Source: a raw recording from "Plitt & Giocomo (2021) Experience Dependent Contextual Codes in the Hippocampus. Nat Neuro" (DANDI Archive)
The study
Head-fixed mice ran virtual linear tracks whose appearance could be blended between two extremes (morph 0 and 1) while hippocampal CA1 was imaged by two-photon microscopy through a cannula. Mice trained mostly on the extremes were compared with mice shown all morphs equally often, to ask how prior experience shapes the coding of position and context.

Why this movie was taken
It is one of many recordings in that collection, not chosen for its content, so it may be uneventful. Awake male mouse F3 (CaMKII-cre), frequent morph group, ran for rewards. Excitatory neurons of the pyramidal layer express GCaMP6f (AAV1-CAG-FLEX), brighter as calcium rises. Left: fluorescence. Right: rise above each pixel's clip median divided by local noise; active cells are bright spots, fine speckle is noise. 140 frames, 0-44.95 s, about 0.32 s apart; each averages 5 raw frames, aligned and smoothed over neighbours, so fast events are blurred. Scale not recorded. Laps (morph): 67 (1) to 0.6 s; 68 (1) 2.8-14.1; 69 (0.5) 16.6-26.1; 70 (0) 28.3-40.9; 71 (0.75) from 43.9 s. Rewards: 9.4, 20.8, 34.1 s. Licking: 6.8-11.1, 20.8-22.2, 32.0-35.4 s. Slowest running: about 14-17 cm/s at 8-12 s, 12 at 20-22 s, 9-15 at 32-36 s.

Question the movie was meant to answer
Which cells become active, when and where in the field, and does their activity relate to track position, morph, reward or running?

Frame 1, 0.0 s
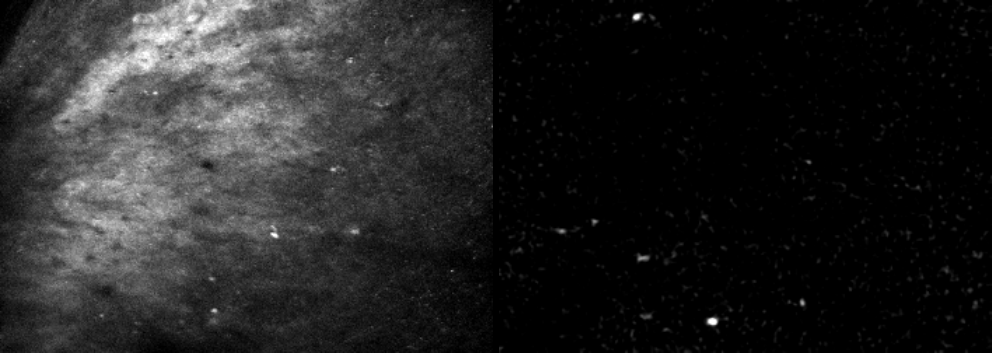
CA1 pyramidal neurons, the main output cells of the hippocampus, are packed in a thin sheet and fire sparsely. In a running mouse, many act as place cells, each firing in a limited stretch of track. Inputs from CA3 and entorhinal cortex drive them, local inhibition keeps most silent, and changed surroundings can make the population remap. Spikes let calcium in through voltage-gated channels, and GCaMP6f brightens within tens to hundreds of milliseconds, then decays more slowly, so each signal trails its spikes. Blending two track appearances tests whether the map shifts gradually or switches, and how experience sets that; this mouse has seen all morphs equally often.

The mouse is now finishing lap 67 (morph 1), and the network is in a sparse state. Only two compact sites rise strongly, one in the densely labelled band, where ring-like somata suggest GCaMP excluded from nuclei, and one far across the field; a few others rise weakly. The close-up region is almost silent. Some steadily bright spots, including the brightest near the centre, show no matching rise, so they probably reflect high baseline fluorescence rather than current firing. The two active cells could be coding the track's end, but one frame cannot separate position from morph or running.

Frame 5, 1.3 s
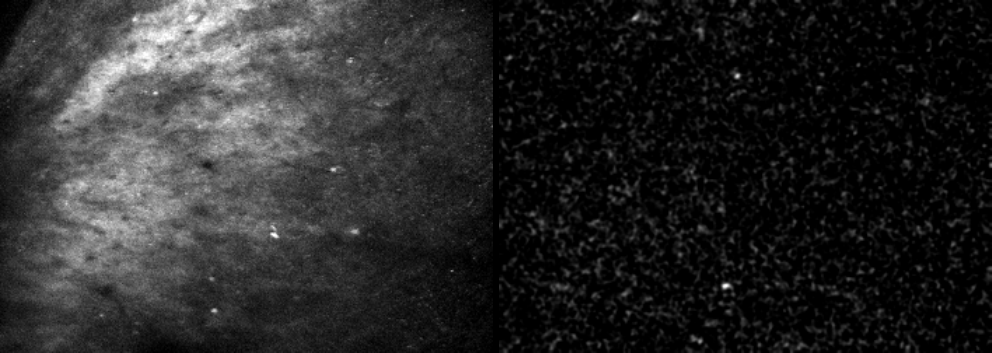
The active ensemble turns over as the mouse leaves lap 67. The two strongest cells hold their calcium rise until about the lap's end: the one in the dense band dims steadily, while the one across the field stays strong to 0.6 s, then drops to a faint remnant by 1.0 s. Three or four weakly active sites are lost even earlier. A sharp fall within a few tenths of a second fits spiking that stopped, with calcium being cleared and GCaMP6f releasing it.

By 1.0 s a different cell near the fading one has come on and stays on, and another, far from it, rises weakly and then strengthens. Both rise between laps, so if they are place cells, their fields may lie in the transition or near the next start; running or chance firing could also explain them. The handover strengthens the track-end idea for the first pair, but only repeated laps can test it. The field-wide speckle is noise, not widespread firing.

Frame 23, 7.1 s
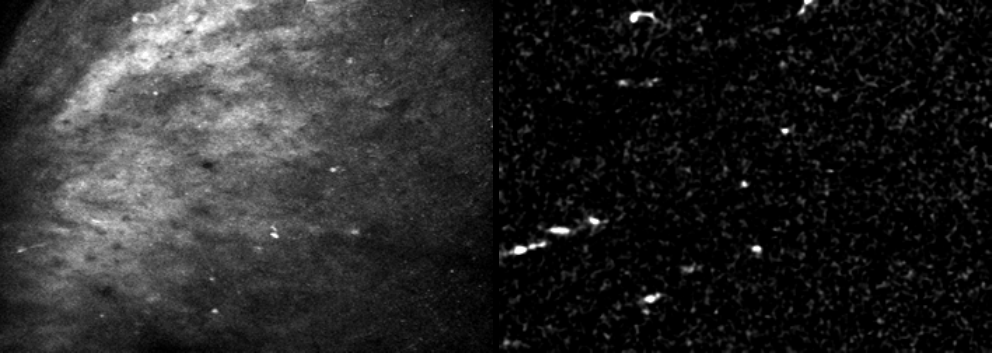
CA1 falls almost silent between laps, then a changing sequence of cells fires as the mouse runs lap 68 (morph 1). By 2.3 s only a faint trace remains of the dense-band cell. Different sites then rise at 2.9-3.2, 4.2 and 4.5-5.2 s, most lasting about a second, as expected of place cells with successive fields, though one lap cannot show this. The site on at 4.5-5.5 s (about 120 cm) is the same far-field cell that was strong at the end of lap 67, so its firing is not confined to the track's end.

From 5.8 s activity broadens, reaching about a dozen sites at 7.1 s. Two aligned segments brighten first (about 190 cm); a third, at the field's edge, joins only at 6.8 s to complete a beaded line, probably one neuron's dendrite weaving through the focal plane. Several compact sites, a linked pair in the dense tissue and a short process at another edge join in. The dense-band spot grows into a curved process; it lies where lap 67's dense-band cell was, so that cell too fires beyond the track's end.

The first segments rise before licking (6.8 s) and reward (9.4 s), so neither triggered them; position or approach to reward remains possible.

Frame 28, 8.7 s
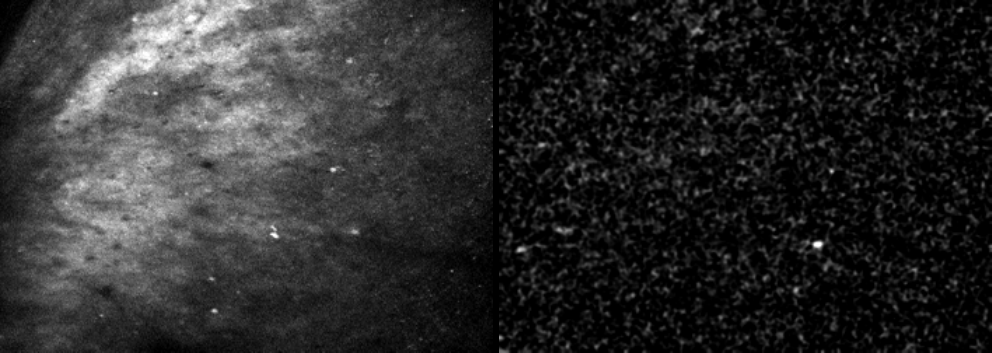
The burst ends as the mouse slows and keeps licking in anticipation, before any reward arrives. By 7.8 s the scattered compact sites have nearly all gone, and the curved process in the dense band has shrunk to a spot that then disappears, so these cells have probably stopped firing while GCaMP6f follows their falling calcium.

The presumed dendrite fades more slowly and unevenly. Its end farthest from the field's edge is lost first, while the part at the edge outlasts the rest and is only faint at 8.7 s. That part was also the last to light, by about 0.7 s, so its whole transient is shifted later. A back-propagating spike crosses a dendrite within milliseconds, so conduction cannot explain the shift. A larger compartment, such as a soma, that fills and clears more slowly could; so could a second neuron with a slightly later field.

At 8.7 s a different site rises abruptly, about 0.7 s before reward. It cannot be responding to delivery, but slowing, licking, position or reward approach could all explain it. Licking alone clearly does not sustain the earlier group. The stronger speckle is noise.

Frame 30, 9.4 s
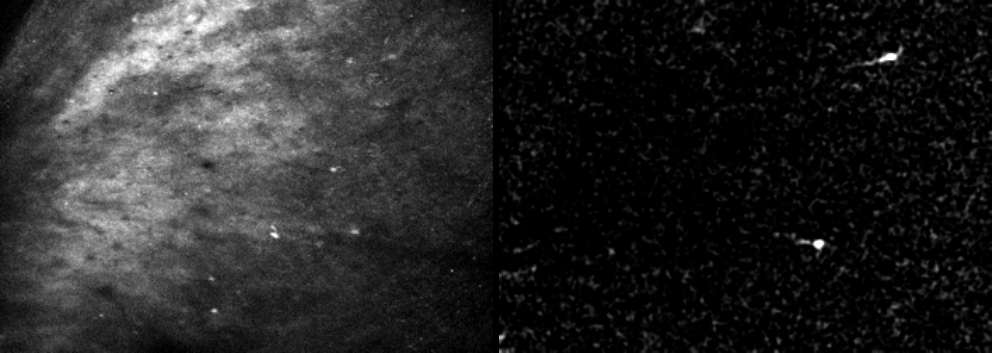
CA1 narrows to two strongly active neurons as the mouse, slow and licking, reaches reward. The site that came on at 8.7 s stays strong, and by 9.1 s a thin process shows beside it. A second neuron, well away in the sparsely labelled region, switches on at 9.1 s and strengthens by 9.4 s, with a long tapering process toward the dense band and a short one opposite. These look like somata with proximal dendrites in the focal plane, probably filled with calcium by back-propagating spikes. The first cell's process may simply have been below noise at 8.7 s.

Sustained signal could mean repeated spiking or slow indicator decay. The second cell starts so close to delivery (9.4 s) that temporal smoothing could make a reward response look anticipatory; position and slowing also fit.

The earlier presumed dendrite is now nearly gone, completing its decline. The dense band's diffuse speckle weakens without any distinct cell switching off, so it says little about firing.

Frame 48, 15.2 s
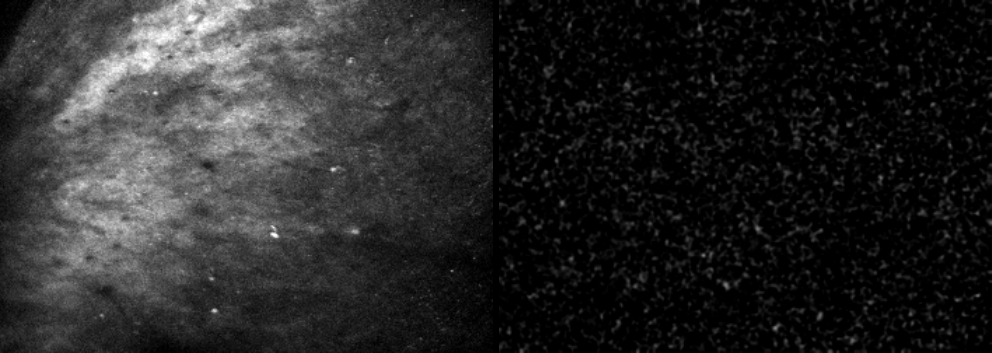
The two neurons active at reward fire again about two seconds later, then CA1 passes activity through other cells. At 10.3 s the neuron in the sparse region has almost vanished and the first is a faint dot, although the mouse is still slow, licking and near 316 cm, so none of these alone sustains their firing. Both return by 11.3 s, which suggests separate bursts under shared drive. The steadily bright spots dim by less than a fifth at 10.3 s, too little for a focus shift to explain the gap. A second spot beyond the sparse-region neuron outlasts it, so it may be a neighbour. A process at the field's edge is faintly raised from 10.3 to 12.3 s.

As licking has ended and the slow stretch finishes, other sites appear at 12.3 s and a largely different few at 13.3 s, consistent with successive place fields. At 13.6-14.2 s the far-field cell that was strong at the end of lap 67 rises weakly, again near the track's end (444 cm), which supports an end-of-track field. The dense-band cell from lap 67 does not.

Two sites then fire strongly at 14.6-14.9 s, just after the lap ended. One is the cell that came on at 1.0 s, also just after a lap at morph 1, so leaving the track may drive it. The plane is silent at 15.2 s.

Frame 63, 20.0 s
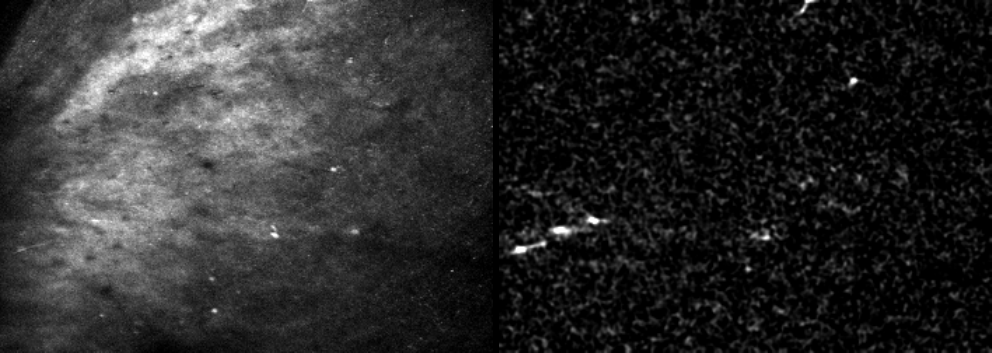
CA1 repeats much of lap 68's firing order as lap 69 (morph 0.5) begins, the clearest sign so far of place coding. Two sites fire between laps, one at 15.5-15.8 s beside the steadily bright central spot and one from 16.2 s that is still clear at 17.5 s, so lap onset triggered neither.

From 17.1 s, cells from lap 68 return at similar track positions: one at about 40 cm then and 50 cm now, one at 60 and 90 cm, one at 75 and 70 cm, and the far-field cell at 120 and 130 cm. The match is incomplete, since sites near 110 and 175 cm are new, and a cell that fired near 60 cm in lap 68 now fires near 220 cm.

At 19.4 s the presumed dendrite's inner end is bright and its middle faint; by 20.0 s all three segments show, also in raw fluorescence, with the edge end again last, by about 0.4 s. Its onset falls near 180 cm, against 190 cm in lap 68, before licking and reward (20.8 s). The short process at another edge also returns, near 220 cm.

Recurrence at morph 1 and 0.5 favours position over a single context. Both laps ran at a similar pace, so time since lap start is not separated from position.

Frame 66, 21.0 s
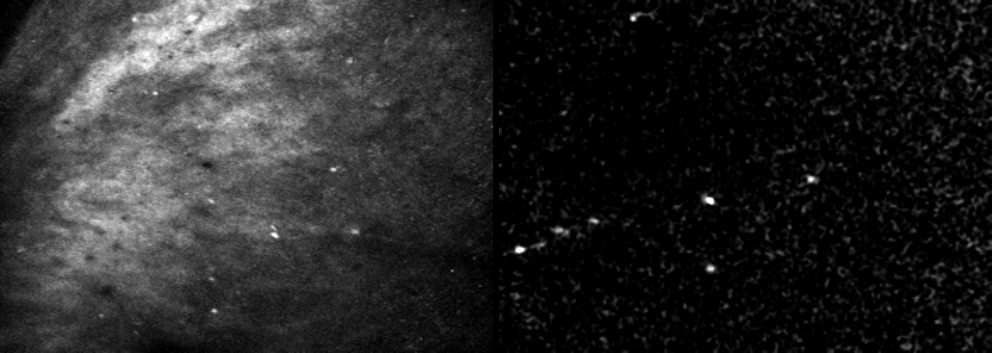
CA1 hands activity from the presumed dendrite to a few compact cells as the slowing mouse reaches reward (20.8 s, about 260 cm). The dendrite stays strong to 20.7 s, then all its segments weaken by 21.0 s, with the edge end again brightest, as in lap 68. It lit near 190 cm in lap 68 and 180 cm here, but some 3.3 s before reward then and only 1.4 s here, so its onset follows position or lap time better than delivery.

A dense-band cell with a short process brightens at 20.4 s and is dimming by 21.0 s. It is the curved cell of lap 68, which peaked near 230 cm then and 255 cm now, a second repeat before the reward site. A central site and another site in sparser tissue also appear at 20.4 s, before reward and licking, so neither triggered them; slowing or position could. The central site strengthens to 20.7 s and persists. One more site, at most faint at 20.7 s, is distinct by 21.0 s; smoothing prevents separating it from reward or lick onset. The other edge's process and the isolated site seen at 20.0 s are silent by 21.0 s.

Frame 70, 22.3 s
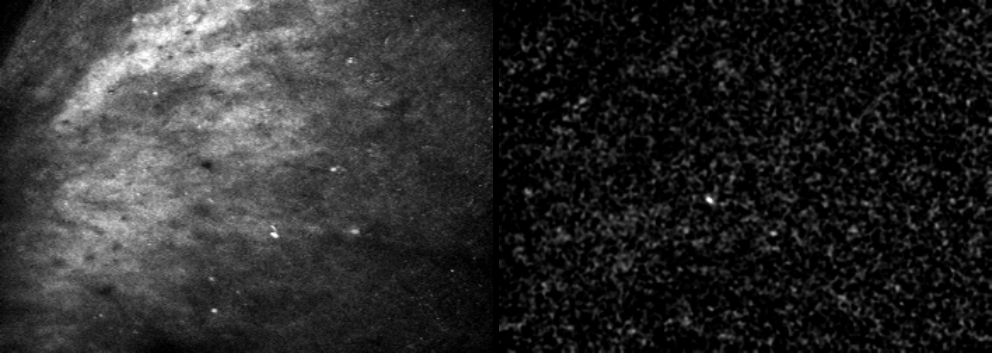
CA1's reward-zone ensemble shuts down within about a second of delivery, then one neuron fires again. The dense-band cell is gone by 21.3 s, when the presumed dendrite's edge end is its only clear remnant. This end again outlasts the rest after lighting last, as in lap 68, which fits a slower compartment or a separate, later cell.

The compact site that appeared around reward stays strong at 21.3 s, dims at 21.7 s and is lost by 22.0 s, while the mouse is still licking. It therefore fired only briefly, and licking alone does not sustain it. The recorded position hardly changes from delivery to 22.0 s (260 and 258 cm), so leaving a place field does not readily explain this shutdown. A brief response to reward, or to the end of running, fits better.

The central cell fades to a faint dot by 22.0 s, then brightens at 22.3 s. Decaying indicator cannot rise again, so it has probably fired a second burst. This comes as licking ends (22.2 s) and the slow stretch closes, much like the paired return at 11.3 s in lap 68. Leaving the reward site or speeding up could drive both. The stronger field-wide speckle is probably noise.

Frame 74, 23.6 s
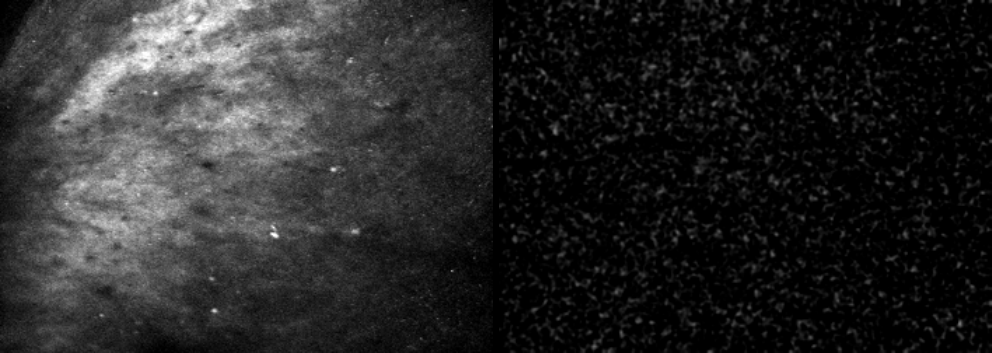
CA1 falls silent in this plane as the central neuron's second burst ends and the mouse leaves the reward site. The cell holds its calcium rise to 22.6 s, is only a faint trace by 23.0 s and is lost by 23.3 s. That quick fall fits spiking that stopped around 22.6 s, with calcium then cleared and GCaMP6f releasing it. The second burst outlasts the end of licking (22.2 s) by a few tenths of a second, so ongoing licking does not sustain it; a short place field or the end of slowing could still explain it.

No distinct cell replaces it by 23.6 s, although the mouse is still running lap 69, so running alone does not keep these cells active. In lap 68, by contrast, other sites were active at a similar time after reward and before lap end. The morph changed from 1 to 0.5, so context-dependent firing is possible, but lap-to-lap variability or differences in position could explain it equally well.

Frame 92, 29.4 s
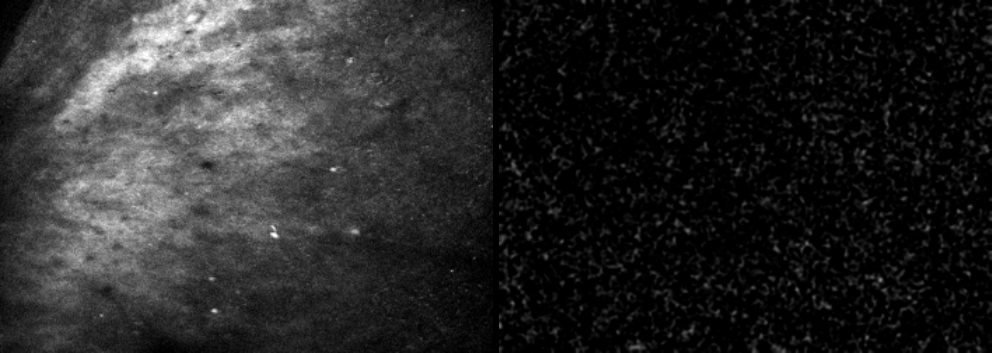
CA1 breaks its silence late in lap 69 (morph 0.5), then falls nearly quiet as the track switches to morph 0. The presumed dendrite's two inner segments rise from about 23.9 s with a weak return of the dense-band cell, and the edge end joins at 24.6 s, again late. By 25.5 s the inner segment is lost while the edge end stays brightest. Having gone dark by 23.3 s, the line has taken in fresh calcium about 3 s after reward, between roughly 330 and 440 cm, without licking or strong slowing. Reward approach alone therefore no longer explains it; a second place field could.

Several weaker sites join, with one strong compact site at 25.2-25.9 s that also fired beside the dendrite at 7.1 s in lap 68. The pair thus fires together both near 240 cm and near the track's end. All are gone by 26.5 s, between laps.

A site touching the steadily bright central spot then rises at 27.5 s, is strong at 27.8-28.1 s and fades at 28.5 s, around lap onset (28.3 s). The steady spots hold their brightness and nothing dims beside it, so this is probably real firing; the same site was active at 20.4 s. No clear cell is active at 29.4 s, so the new appearance has not yet recruited a distinct ensemble here.

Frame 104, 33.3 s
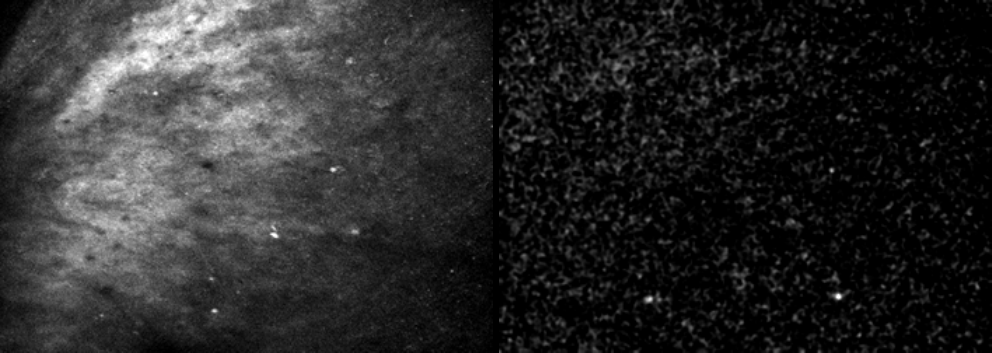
CA1 recruits a different ensemble on the morph 0 track, so the quiet at 29.4 s was only a pause. None of the clear cells that fired between about 40 and 130 cm on both laps 68 and 69 fires strongly here. Instead one sparse-region cell appears at 30.1 s and is strong by 30.7 s, when several others join. A second peaks near 31.4 s and a third near 32.0 s, each then fading. This staggered turnover fits successive place fields, and the change of cells fits remapping, though lap-to-lap variability is possible.

Some cells do return. Two linked sites in the densely labelled tissue, bright by 32.0 s (about 195-205 cm) and nearly gone by 33.0 s, also fired near 230 cm in lap 68, yet not in lap 69. A compact site peaking at 32.7 s (about 215 cm) likewise fired near 230 cm in lap 68. These cells may keep similar fields at morph 1 and 0. Licking continues after the pair fades, so it does not sustain them.

The presumed dendrite shows no beaded line about 3 s into this lap; only its edge end is weakly raised at 30.4-31.7 s, mostly without the rest, which hints at separate cells. Its weakness suggests context dependence, though a skipped response is possible. Two small sites remain at 33.3 s.

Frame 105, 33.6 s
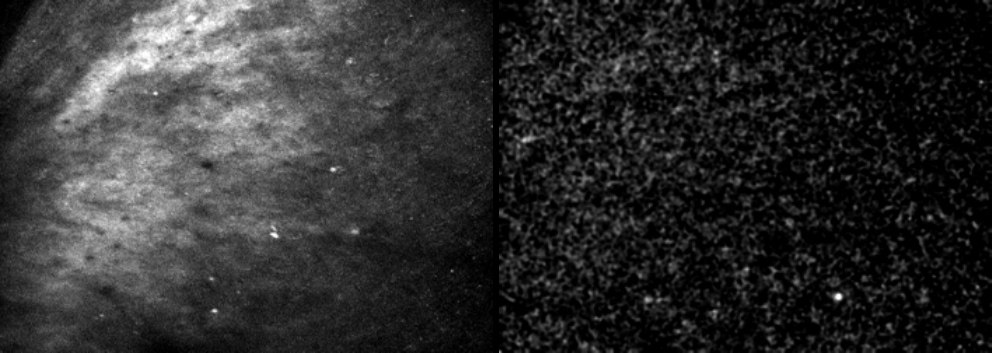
CA1 narrows to one strongly active site as the slow, licking mouse nears reward on the morph 0 track. Of the two sites present at 33.3 s, the one in the sparsely labelled region, on since 33.0 s, strengthens slightly. The other has been dimming since 32.7 s and is weaker still, though visible, so its neuron has probably stopped firing while calcium is cleared gradually. Their opposite courses under the same licking and slowing argue against either behaviour simply driving both.

The persistent site came on before delivery (34.1 s), so reward did not trigger it. Reward approach, position or slowing could, as for the cell that rose 0.7 s before reward in lap 68.

A short streak near the outer end of the dense band, barely above noise at 33.3 s, also brightens, perhaps a process carrying calcium from a newly active neuron. It is still weak, and no beaded line accompanies it. The diffuse increase in speckle shows no other distinct cell and is probably noise.

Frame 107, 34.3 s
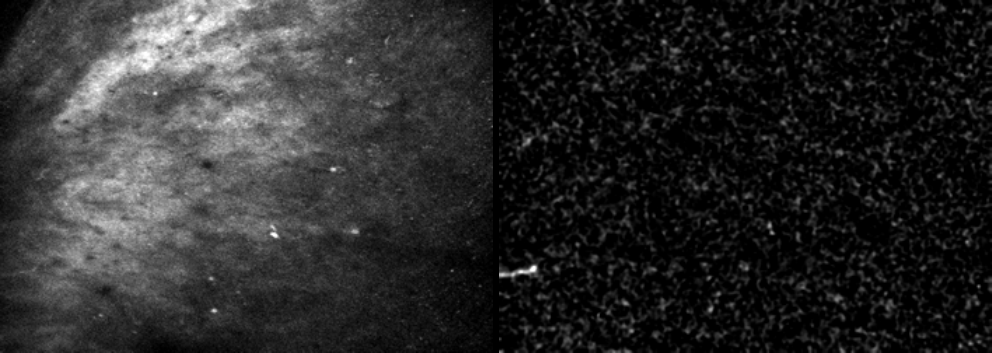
CA1 hands activity from one neuron to another around reward delivery (34.1 s) on the morph 0 track. The sparse-region site stays strong to 34.0 s and is almost lost by 34.3 s, although the mouse is still slow and licking, so neither sustains it. Spiking probably stopped near delivery, with calcium cleared and GCaMP6f releasing it.

Meanwhile a short process entering from the field's edge lights faintly at 34.0 s and strongly by 34.3 s, brightest at its inner end. It is probably a proximal dendrite, perhaps with its soma, filled with calcium by spikes. It lies along the faint process that showed about 1-3 s after reward in lap 68, so the same neuron may be active around reward at both sites, although none was clear after lap 69's reward. Its onset is too close to delivery, given the smoothing, to separate reward response from position or anticipation.

The dense-band streak becomes more compact at 34.0 s, then dims, so any firing there was weak and brief.

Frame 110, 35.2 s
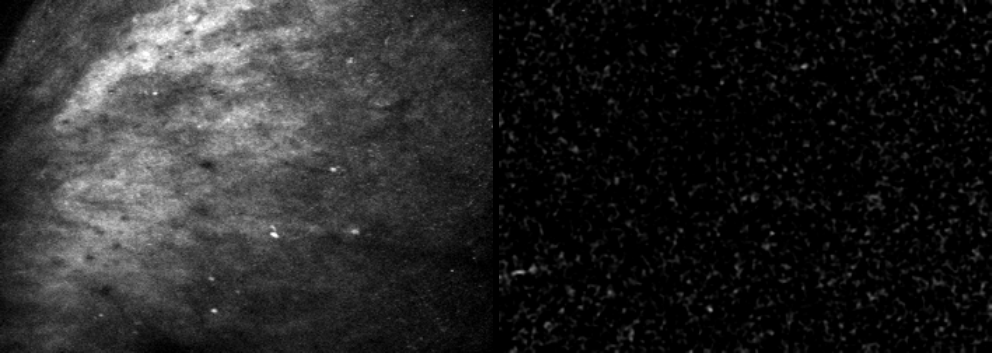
CA1's reward-time activity in this plane dies away within about a second of delivery, while the mouse is still slow and licking. The process at the field's edge holds its calcium rise to 34.6 s, is weaker by 34.9 s and leaves only a faint remnant by 35.2 s. This graded loss fits a brief burst that ended around 34.6 s, followed by calcium clearance and GCaMP6f decay. Licking and slowing outlast the response, so neither alone sustains it. The recorded track position is also the same at 34 and 36 s (253 cm), so leaving a narrow place field does not readily explain the decline. A short response to reward fits better, though one lap cannot prove it.

The part nearest the edge is lost first and the inner end later, so calcium either rose less or cleared faster there, perhaps because that stretch is thinner or partly out of focus.

Two compact sites rise weakly at 34.6 s, and one peaks at 34.9 s before both fade. They coincide with steadily bright spots, so slight tissue motion could mimic firing. No clear new ensemble replaces the process by 35.2 s.

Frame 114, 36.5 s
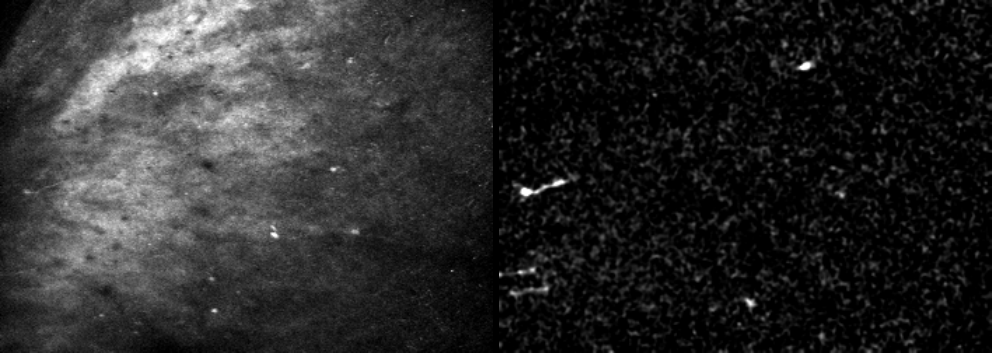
CA1 recruits a new ensemble as licking stops (35.4 s) and the mouse's slow stretch ends on the morph 0 track. One sparse-region site, faint at 35.2 s, brightens from 35.6 s and keeps strengthening. At 35.9 s a compact spot and an aligned segment light near the field's edge, then join into one bright structure by 36.2 s that also shows in raw fluorescence. This is probably a soma or thick proximal dendrite with a thinner branch, filled with calcium by repeated spikes.

Two thin processes at the same edge strengthen more gradually. The upper one lies where the reward-time process faded, so that neuron may be firing again, since indicator decay cannot reverse. Another compact site comes on at 36.5 s; a small flicker at 35.9 s coincides with a steadily bright spot and may be motion.

Renewed firing about 1.5-2 s after delivery now follows all three rewards, but largely in different cells. The first cells here light while the recorded position has stayed at 253 cm since reward, so entering a new place field is an unlikely trigger for them. The end of consumption, or the restart of running, fits better; ongoing licking cannot explain it.

